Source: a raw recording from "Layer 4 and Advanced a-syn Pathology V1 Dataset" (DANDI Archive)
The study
Alpha-synuclein preformed fibrils, which seed Lewy-like aggregates, were injected into mouse primary visual cortex (V1). Neuronal calcium was then imaged in vivo, in layer 4 at 3-6 months and in another mouse line at an advanced stage.

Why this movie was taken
It is one of many runs, spontaneous or with visual stimulation, collected to follow V1 activity after injection. This is live Scnn1a-Cre:GCaMP8s mouse 1087 at 5 months; the file does not say whether it got fibrils or was a control. The run is labelled DG, read as drifting gratings; stimulus times are not stored. Two-photon GCaMP8s, mainly in layer 4 excitatory neurons, brightens when they fire and does not label aggregates. Left: fluorescence, fixed contrast. Right: same field, dF/F above each pixel's 30th percentile in this clip, 0% (black) to +153% (white); fine speckle is noise, embossed edges are tissue motion. The clip covers 0-59.6 s of a longer run (raw frames 857-1456 of 1500, 10 Hz), 150 frames 0.4 s apart, each averaging 4 raw frames, so fast events are blurred. Frames were rigidly aligned, smoothed and downsized; bleaching was not corrected. Spatial scale is not recorded.

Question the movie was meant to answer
Which cells, if any, change in calcium signal during this visual stimulation run, when, and are the changes isolated or shared across the field?

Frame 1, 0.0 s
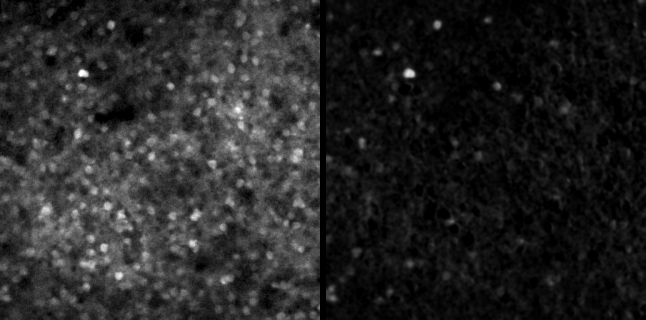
Packed layer 4 excitatory neurons of mouse V1 fill this field as small round cell bodies, set in a haze of GCaMP8s-filled dendrites and axons; the unlabelled elongated gap is probably a blood vessel. In mouse V1 generally, these cells receive visual input from the thalamus, amplify it through recurrent connections and pass it mainly to layer 2/3, while local inhibition keeps firing sparse. Spikes open voltage-gated calcium channels, calcium binds GCaMP8s, and the cell brightens, then fades as calcium is pumped out. Gratings normally drive cells tuned to their orientation or direction, whereas arousal and locomotion can shift many cells together. The experiment asks whether fibril-seeded alpha-synuclein pathology disturbs this activity, but this mouse's treatment is unknown and aggregates cannot be seen.

The network is now in a sparse, low-activity state. One neuron near the vessel stands far above its own baseline, so it is probably firing or has just fired a burst; a handful of scattered cells, including several in the close-up, are modestly raised. Most somata and the surrounding neuropil sit near baseline, including many that look bright in raw fluorescence, which therefore reflects resting indicator level rather than current firing. Nothing yet suggests a shared response, and whether a grating is on is unknown.

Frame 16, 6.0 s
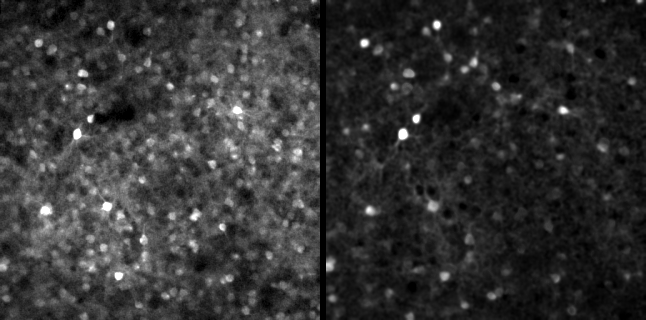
The layer 4 network moves from sparse firing through two shared pulses. The neuron that was brightest at the start loses about 40% of its signal in 1.2 s, then lingers until about 3.6 s, so it probably keeps firing at a lower rate. Meanwhile the vessel-edge cell, a top-edge cell and one to the right of the vessel rise at 0.4 s and again, more strongly, at 2.0 to 2.4 s, when neuropil lifts across the field nearly as much as it will at 6.0 s. By 4.8 s the field is nearly quiet apart from one newly active cell right of centre.

From 5.6 to 6.0 s about 25 separated neurons are raised together. The same three cells fire again, so part of the ensemble is shared between pulses, while the vessel-edge cell's neighbour joins only weakly in the first and becomes one of the strongest in the second, with calcium signal extending into a process, probably a dendrite. Rising neuropil is consistent with synchronous activity in dendrites and axons, so shared input such as a grating or an arousal change is plausible. Most somata remain weak, so recruitment is selective. A small focal shift could add to the newly visible processes, but would not readily explain the strongest rises.

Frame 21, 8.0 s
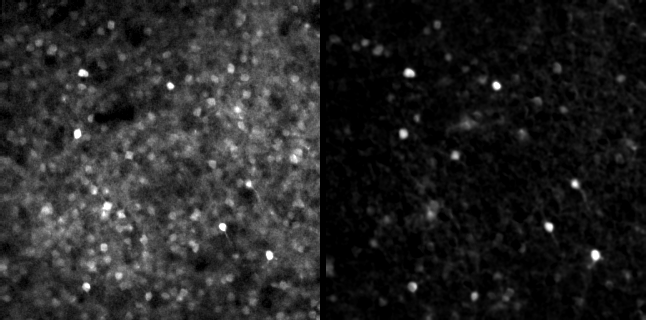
Activity passes from one set of layer 4 neurons to another while the shared component dies away only gradually. Most cells raised at 6.0 s fade over the next 1 to 2 s as calcium is cleared; the vessel-edge cell dims early, but its neighbour is still raised at 8.0 s, so it probably fired more or longer. Neuropil stays near its peak until 6.8 s and falls step by step to 8.0 s, suggesting that synchronous activity in dendrites and axons tapers off.

Meanwhile the cell above the vessel that was brightest at 0.0 s fires again, jumping at 6.8 s, another to its right, also active earlier, climbs again from 7.2 s, and by 7.6 s three separated neurons toward the lower right are strong, with calcium signal extending into thin processes, probably dendrites. This turnover as neuropil declines would fit a change of grating drive onto differently tuned cells, but ongoing spontaneous firing fits too. Tissue motion at 6.8 to 7.2 s, perhaps the mouse moving, precedes some of these rises; a focal shift alone would hardly brighten so few cells so strongly.

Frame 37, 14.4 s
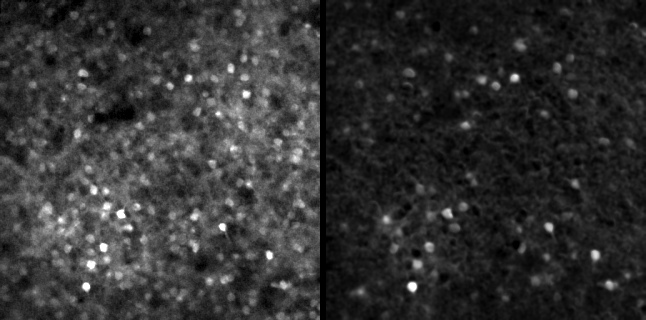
The layer 4 network hands over to new cells, falls nearly silent, then recruits a local group of neurons in two shared pulses. The cells active at 8.0 s mostly decline as firing eases and calcium is cleared, although a cell at the vessel's right end and one below it strengthen to a peak by 8.4 to 8.8 s; the vessel-edge cell at the left end stays weak. A neuropil rise at 10.0 s accompanies a few new cells toward the upper right, one reaching display saturation by 10.4 s, and by 12.4 s nearly all somata and neuropil are close to baseline.

By 13.2 s a cluster at lower left has switched on, while the lower-right neurons, dimmed at 12.4 s, rise again. Neuropil lifts with this onset, returns to baseline by 14.0 s and lifts more strongly at 14.4 s, so shared drive comes in pulses about 1 s apart. The lowest cell of the cluster holds through the gap and is strongest at 14.4 s, so it probably keeps firing. Clustered recruitment with shared neuropil suggests common thalamic or recurrent input, perhaps a grating, but an arousal change remains possible. Resting cell bodies stand out as dark spots against the raised neuropil.

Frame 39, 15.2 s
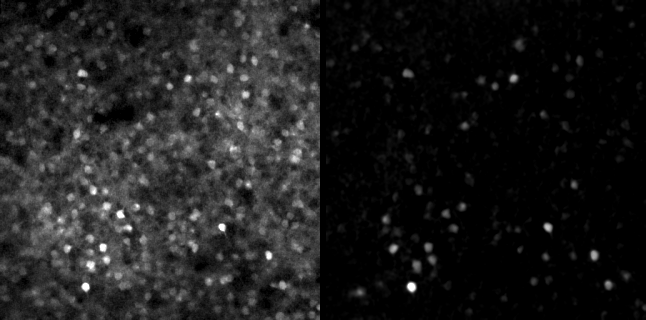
The shared part of the response collapses while the lower-left layer 4 neurons stay active, so the event narrows to a local ensemble. Neuropil signal is weaker by 14.8 s and near baseline by 15.2 s, suggesting that synchronous calcium entry into dendrites and axons has stopped. Somata fade more slowly, probably because thin processes clear calcium faster than cell bodies, or because some cells keep firing. The lowest cell remains the strongest, though its level saturates the display.

Within the cluster, membership shifts: the bright cell at its upper right dims, followed by the one at its upper left, while a left-hand cell and another on the right brighten by 14.8 s and stay raised at 15.2 s, so firing is staggered rather than one synchronized burst. Lower-right neurons also persist, declining by 15.2 s. The dark spots vanish as neuropil falls, as expected of resting somata that had been outlined by active neuropil; a small focal shift could add to the earlier lift, but the spots alone do not show one.

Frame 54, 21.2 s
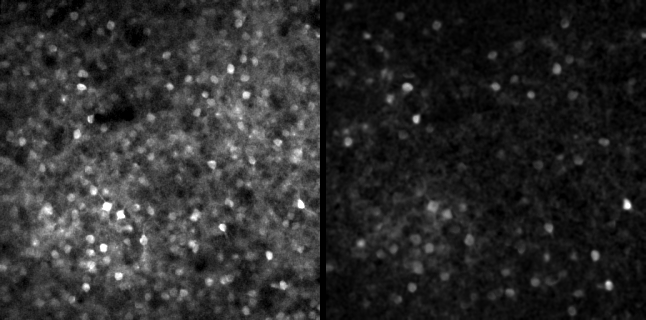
The layer 4 network keeps a lower-left core firing while short shared pulses come and go, and different cells take the lead. In the ensemble, a cell at its upper right builds from 16.0 s and leads at 17.2 to 18.4 s, while the lowest cell stays saturated until 16.8 s and then dims over several seconds. GCaMP8s usually decays faster than that, so these cells probably keep firing at a falling rate.

Neuropil rises at 16.0 to 16.4, 17.6 to 18.0 and 18.8 s, falling close to baseline between pulses. An upper-left cell switches on at 18.0 s and a lower-right neuron re-brightens at 18.8 s, each within one of these lifts, so shared input could be recruiting them, although few other cells answer. A right-edge cell is strongly active by 20.0 s, and the vessel-edge cell strengthens. By 21.2 s neuropil rises again, about twice as much around the lower-left ensemble as elsewhere, with many somata there only modestly raised. This local bias fits shared thalamic or recurrent drive, perhaps from a grating, though out-of-focus signal could contribute.

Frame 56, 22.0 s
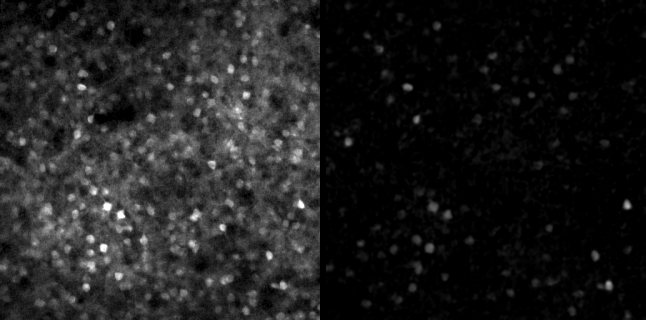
The shared rise at 21.2 s ends almost at once, so it was another brief pulse rather than the start of a sustained response. Neuropil falls to near baseline by 21.6 s, including around the lower-left ensemble, which suggests that synchronous calcium entry into dendrites and axons stopped. The tissue pattern stays steady through this drop, so a focal change is an unlikely explanation.

Somata fade more slowly. The right-edge cell stays strong at 21.6 s, then declines with the vessel-edge cell and the one above the vessel, as expected when firing eases and calcium is cleared. In the lower-left ensemble, several cells remain modestly raised and change little from 21.6 to 22.0 s, so some probably still fire at a low rate. No new group replaces them, so the network is drifting back toward its sparse state, with no clear sign of continuing common drive.

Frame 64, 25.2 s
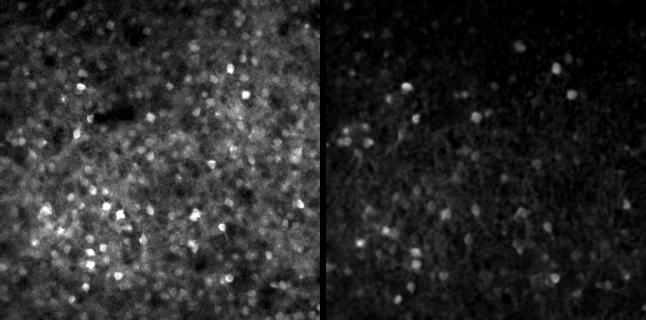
The layer 4 network leaves its quiet phase through a series of short shared pulses, each with a partly different set of cells. A first lift at 22.8 s raises a left-edge pair and several lower-left cells, and neuropil is dark again by 23.2 s. It lifts once more at 23.6 s before most somata strengthen, and by 24.0 s separated groups are active: a left-edge trio, cells right of the vessel, and two lower-left neurons, one with signal in radiating processes, probably dendrites. Neuropil dips at 24.4 s, and most of these cells ease by 24.8 s as calcium is cleared.

At 25.2 s another lift brings in a further set. An upper-right pair and a stacked lower-left pair strengthen, more left-edge cells appear, and a lower-left neuron that had dimmed fires again, while a lower-left cell still raised at 22.8 s has faded, so the ensemble turns over rather than simply reactivating. Neuropil rising early suggests shared thalamic or recurrent input, from a grating or arousal. Slight tissue motion at 22.4 s hints at movement, but focal shift would not explain such staggered, strong somatic rises.

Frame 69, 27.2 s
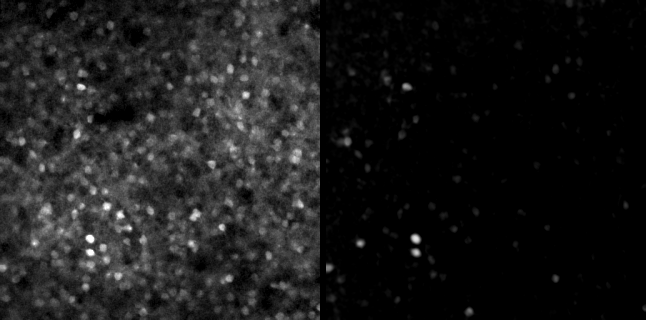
The layer 4 network sheds its shared response and narrows to a few strongly active neurons at lower left, recruited one after another. Of the stacked pair raised at 25.2 s, the upper cell fires hard by 25.6 s, with calcium signal briefly visible in thin processes, probably dendrites, while the lower one fades. A third cell just above them, faint at 26.0 s, climbs from 26.4 s and becomes the strongest by 26.8 s. Neighbours can share input, but these staggered onsets point to cell-specific timing; nothing here shows that one cell drives the next.

Neuropil falls by 26.0 s, rises briefly at 26.4 s, then nearly vanishes by 27.2 s, so that pulse may reflect renewed shared input as the third cell was joining. The upper-right pair and most other somata fade as calcium is cleared, and the cell above the vessel dims last, whereas a bottom-edge cell newly brightens. The tissue pattern stays steady as the field darkens at 27.2 s, so this looks like a real loss of activity rather than a focal shift.

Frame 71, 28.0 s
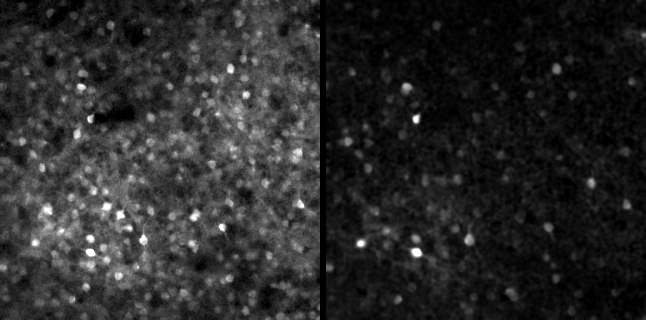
The layer 4 network leaves its brief quiet phase and starts another shared rise, again with neuropil leading. Calcium signal lifts weakly across the field at 27.6 s while most somata are still faint; by 28.0 s scattered cells join on the right side and upper right, and neuropil is strongest around the lower-left ensemble. The vessel-edge cell goes from faint to one of the strongest within 0.8 s, so it probably bursts.

Within the ensemble, the third cell fades while the neighbour just below it strengthens again, and a left-hand cell climbs steadily. A right-hand member switches on with signal in a process, probably a dendrite. These opposite changes in adjacent cells argue for selective firing; a focal shift could add to the field-wide lift.

Since 22.8 s, shared lifts have come irregularly, about 0.8 to 1.6 s apart, so their timing does not point to repeated grating presentations; arousal or spontaneous network fluctuations could produce it as easily.

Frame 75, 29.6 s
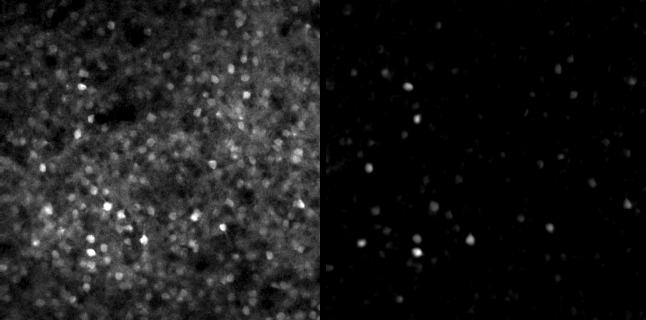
The layer 4 network keeps a small ensemble firing while its shared drive comes in short pulses. Neuropil drops by 28.4 s, returns at 28.8 s about as strongly as at 28.0 s, then is near baseline from 29.2 s. With the second pulse, the right-hand ensemble member, which had dimmed, strengthens through 29.2 s with signal in its process. A left-edge neuron and one central to the ensemble also build, and the cell above the vessel brightens again, so some neurons probably receive renewed thalamic or recurrent input.

The upper cell of the original stacked pair, now the lower of the two bright neighbours, stays strongest throughout, and the left-hand cell declines only slowly until 29.2 s, suggesting continued firing. The vessel-edge cell fades by 29.6 s, as calcium is cleared. The vessel outline blurs then, so a focal shift probably exaggerates the last step of darkening, though neuropil had already fallen. Such brief pulses, just under a second apart, look more like ongoing network fluctuation than a sustained response to one stimulus.

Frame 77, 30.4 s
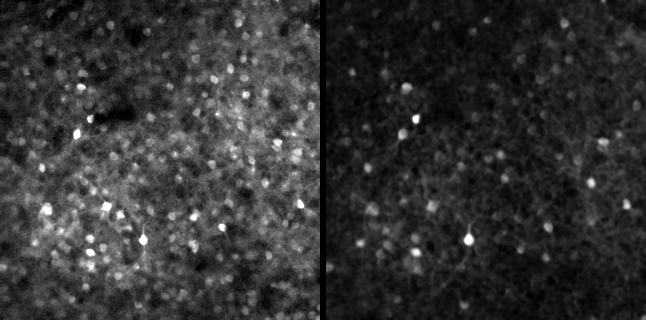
The layer 4 network abruptly re-enters a shared active state, with selected neurons firing hard on top of a field-wide lift. At 30.0 s the cells left from the last pulse are mostly holding or slowly fading and neuropil is barely raised; by 30.4 s neuropil rises across the field and somata join together, within one 0.4 s step.

The right-hand ensemble member jumps to display saturation, with calcium signal in processes above and below it. Its spikes probably spread calcium into dendrites, most likely basal ones if the plane lies parallel to the surface, as is usual. The vessel-edge cell bursts again, its lower-left neighbour joins with signal in a process, several right-side cells switch on, and left-edge cells that had been fading rise again. The long-active cell of the stacked pair hardly changes, and most other somata gain little beyond the general lift, so recruitment is selective.

Slight tissue motion at 30.0 s makes arousal or movement as plausible as a grating. The vessel also sharpens, so refocusing may inflate the neuropil lift, but hardly the strongest somatic jumps.

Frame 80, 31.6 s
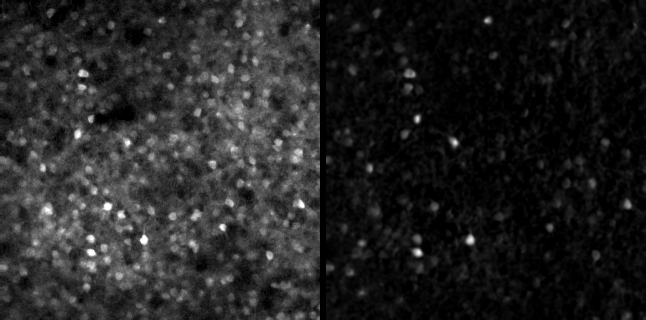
The layer 4 network's shared pulse weakens by more than half within one 0.4 s step, leaving calcium to decay in the recruited somata while a few other neurons begin firing. Neuropil then lingers at a low level through 31.2 s and eases by 31.6 s, suggesting that the strongest synchronous calcium entry into dendrites and axons was brief. Cells on the right side fade together, as calcium is cleared without much new firing. The right-hand ensemble member loses the signal in its processes before its soma, which is still bright at 31.6 s. The vessel-edge cell dims slowly, whereas the long-active cell of the stacked pair stays strong and probably keeps firing.

Above the vessel, activity passes between neighbours: the upper cell, the one brightest at 0.0 s, strengthens as the one below it dims. By 31.6 s a neuron just below the vessel's right end switches on abruptly, and another near the top edge strengthens. With neuropil weak and falling, these look like cell-specific responses, to differently tuned input or ongoing spontaneous activity. Slight tissue motion at 31.6 s makes faint lines beside the new cell unreliable as dendrites, but would hardly explain its strong soma.

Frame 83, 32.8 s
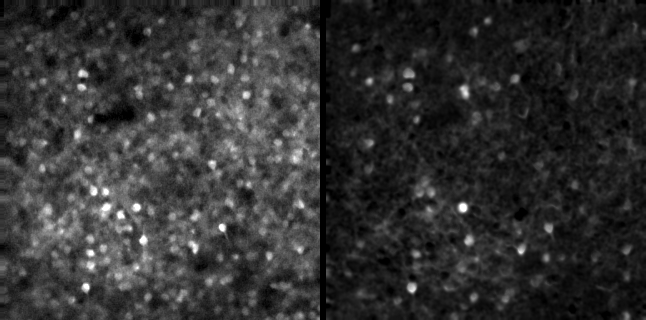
The layer 4 network passes from near silence into another shared rise, led by different neurons. At 32.0 s neuropil is almost dark while one neuron right of centre switches on alone. A field-wide lift follows at 32.4 s as existing somata dim. By 32.8 s separated cells strengthen together: a neuron above the vessel's right end, the bottom-left cell that led the cluster at 14.4 s, a tight group above the lower-left ensemble, and a nearby cell that goes from faint to display saturation within 0.4 s, probably a burst. Lower-right neurons also rise, one with signal in a thin process, probably a dendrite.

Neuropil is strongest around the ensemble, yet the long-active cell of its stacked pair fades at last, so membership turns over again. Marked tissue motion and blur at 32.4 to 32.8 s make movement-related arousal plausible alongside a grating. They also probably inflate the field-wide lift and may hasten the dimming of the cell below the vessel, so the strongest new somata are the firmer evidence for firing.

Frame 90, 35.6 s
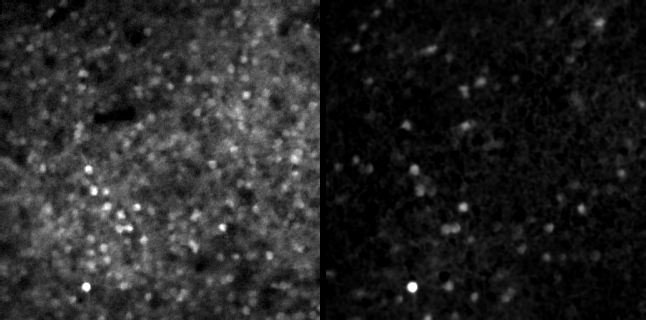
The shared drive ebbs and partly returns while individual layer 4 neurons keep switching on at different times. Neuropil falls through 33.6 s to a low level at 34.0 s, lifts moderately again from 34.4 to 35.2 s, then weakens. A neuron below the vessel's left end builds from 33.2 s to a peak at 34.0 s, with calcium signal in several radiating processes, probably dendrites. These lose most of their signal by 34.4 s while the soma fades over about 2 s, as expected if thin processes clear calcium faster, though a focal shift could also hide them. Scattered upper-field cells are also raised at 33.6 to 34.4 s, then mostly decline.

The bottom-left neuron reaches display saturation by 33.2 s and stays there, so it probably keeps firing, although saturation hides any slow decay. The earlier burst cell dims, then re-brightens at 35.2 s late in the second lift, as a cell above the tight group and a pair below it, rising since 34.8 s, strengthen. The latter remain raised at 35.6 s as neuropil weakens, suggesting that selected neurons fire on top of a modest shared drive, whether or not a grating is on.

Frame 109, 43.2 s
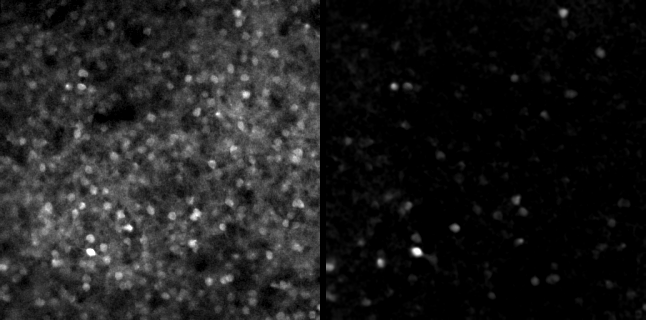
The layer 4 network turns over its active cells, falls nearly silent, and then restarts on a shared lift. At 36.4 s a scattered set switches on with almost no neuropil rise: a left-edge cell, one below the vessel's right end and several lower-field cells. A change of image plane then probably adds to the weaker ones. The pair from 35.6 s has faded by 36.8 s, and most new cells subside by 38.0 s, though an upper-right neuron strengthens and stays raised for several seconds. The bottom-left neuron leaves saturation by 37.2 s and is near baseline by about 41 s, slower than GCaMP8s decay alone, so its firing probably tapers off.

Weak field-wide lifts between 38.4 and 41.2 s recruit few somata, and embossed edges at 40.8 s suggest tissue motion. A stronger lift at 42.4 to 42.8 s, biased to the left, brings the stacked-pair cell that had been active from 25.2 to 32 s back from faint to saturation, with signal in a process by 43.2 s, probably a dendrite after a burst. Two cells above the vessel brighten in the same lift. Shared input is therefore plausible at onset, although the image also refocuses, and the cell's saturation outlasts the neuropil, which is dark at 43.2 s.

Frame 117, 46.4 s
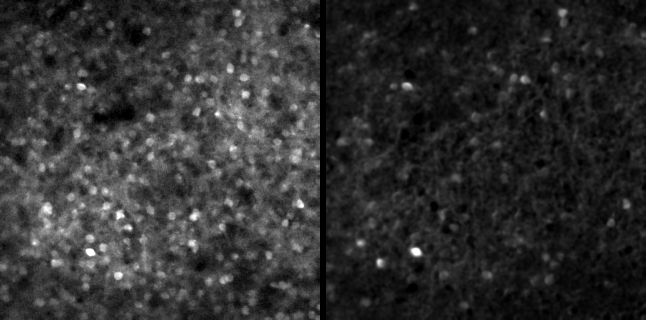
The layer 4 network falls back to near silence while one neuron fires in repeated bouts, then enters a field-wide lift that recruits few somata. The lower-left neuron that saturated at 42.8 s loses most of its process signal by 43.6 s and its soma dims through 44.0 s. It jumps back to saturation at 44.4 s, dims again by 45.6 s, when it is nearly the only active cell in the field, and saturates a third time at 46.0 s. Such re-brightening cannot come from slow calcium clearance, so separate bursts are likely.

Most other cells fade by 43.6 s, as calcium is cleared. A neuron up and to the right of this one switches on by 44.4 s, during a faint lift, and fades slowly through 45.2 s after neuropil has gone dark, suggesting cell-specific firing.

At 46.0 s signal rises across the field with embossed edges and dark spots, so tissue motion or refocusing probably contributes heavily. Firmer evidence of new firing is the bursting cell's left-hand neighbour, nearly silent at 45.2 s and strong again by 46.4 s. Above the vessel, one cell brightens sharply at 46.4 s while its left neighbour stays weak, arguing for selective recruitment, perhaps with arousal-related movement.

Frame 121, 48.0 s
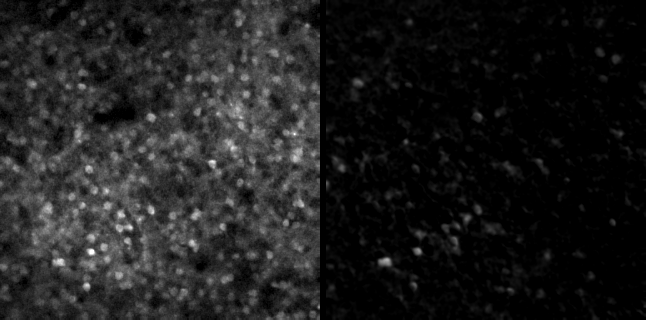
The layer 4 network drops from the field-wide lift to its sparse state, and the long-lasting lower-left neuron finally leaves saturation. This cell holds through 46.8 s, then dims in steps to a modest level by 48.0 s, as expected if repeated spiking stops and calcium is cleared. The cell above the vessel fades over about the same time. Its left neighbour, which I cited as evidence of selective recruitment, strengthens by 46.8 s, so the two differ partly in timing.

Tissue moves strongly at 47.2 to 47.6 s, blurring cells and leaving embossed edges and rings, so the patchy rise at 47.6 s is poor evidence of shared firing. Once the image settles at 48.0 s, several lower-left ensemble cells and one at the vessel's right end remain modestly raised, and the formerly saturated cell's left neighbour has brightened again. These probably reflect selective firing, perhaps around a movement, although refocusing could contribute to them and to the near-black neuropil.

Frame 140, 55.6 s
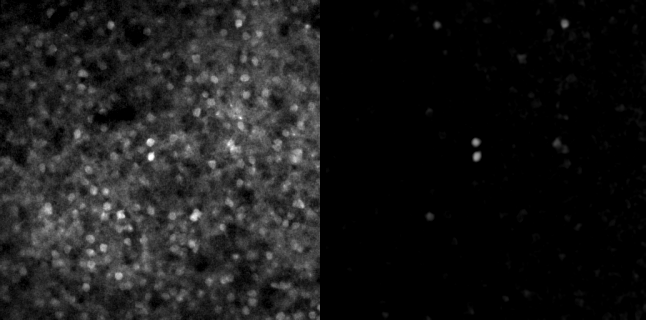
The layer 4 network shifts from residual lower-left activity to a small, widely spaced set of neurons that rise and fall together in two waves. The ensemble fades from 48.0 s as calcium is cleared. One neuron to its right is raised by 48.4 s and strongest at 50.4 s, during a field-wide lift that is gone by 51.2 s.

Two adjacent neurons below and right of the vessel then switch on. The lower is slightly raised at 52.0 s, and both are strong by 52.8 s, when two distant cells near the top edge also strengthen; all four ease by 53.6 s. A brief field-wide lift at 54.0 s starts a second wave: the pair and the top-edge cells peak at 54.4 s, the upper member of the pair just reaching display saturation, and one cell in the ensemble joins. Neuropil has gone dark by 54.8 s, and all five dim by 55.6 s, so their firing has probably eased. Distinct somata with matched timing suggest shared thalamic or recurrent input, perhaps to similarly tuned cells during a grating, although spontaneous co-activity would look the same. Motion would hardly brighten so few cells so strongly.

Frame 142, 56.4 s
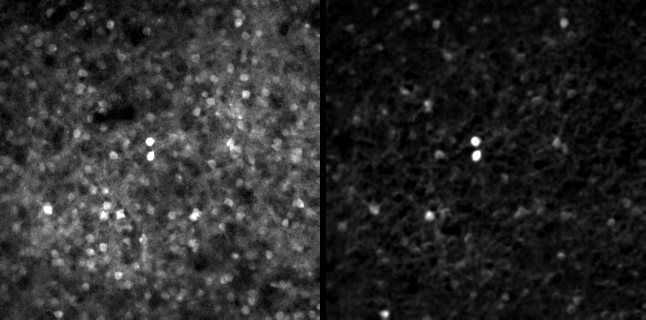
The layer 4 network re-enters an active state, and part of the small co-active set fires again before its calcium has cleared. The adjacent pair below and right of the vessel holds at an intermediate level through 56.0 s, then both cells jump to display saturation within one 0.4 s step, well above their 54.4 s level, probably with a new and larger burst. The lower-left ensemble cell also strengthens sharply, and a bottom-edge neuron goes from faint to strong. The two distant top-edge cells gain little beyond the general lift, so the five neurons grouped at 54.4 s do not share every input, which weakens the case for one common drive.

Two left-hand cells are slightly raised at 56.0 s, before the field-wide rise. Neuropil activity may contribute to that rise, but embossed edges and one of the most abrupt changes of tissue pattern in the clip point to tissue motion at 56.4 s. Movement-related arousal could therefore accompany the firing, as could a grating, while the modest new somata remain uncertain.

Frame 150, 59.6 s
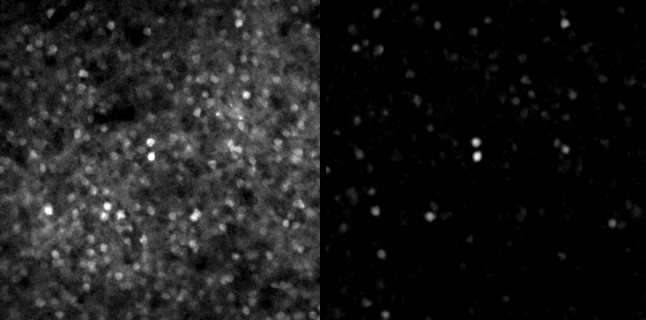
The layer 4 network keeps the adjacent pair near the vessel firing while two more shared lifts recruit other neurons, then eases as the clip ends. The pair stays at display saturation through 59.2 s and dims at 59.6 s, so repeated spiking probably lasted about 3 s, although saturation hides any early decay. The lower-left ensemble cell stays strong, peaking near 57.6 and 58.8 s, then dims, while the bottom-edge neuron fades gradually as calcium is cleared.

Neuropil drops by 56.8 s and lifts at 57.2 to 57.6 s, when a neuron near the upper-left edge and several upper-right cells brighten. It is dark at 58.0 s and lifts again at 58.4 to 58.8 s: a lower-left cell switches on, an upper-left group builds, a top-edge cell nears saturation, and about 20 cells are raised together, so this is recruitment by shared input more than one-by-one joining. Many scattered somata remain modestly raised at 59.6 s with neuropil dark, perhaps partly through refocusing.

Overall, the clip shows selective, shifting neuronal activity punctuated by brief shared lifts, some inflated by motion. Without stimulus times, grating responses cannot be separated from arousal or spontaneous firing, nor linked to pathology.

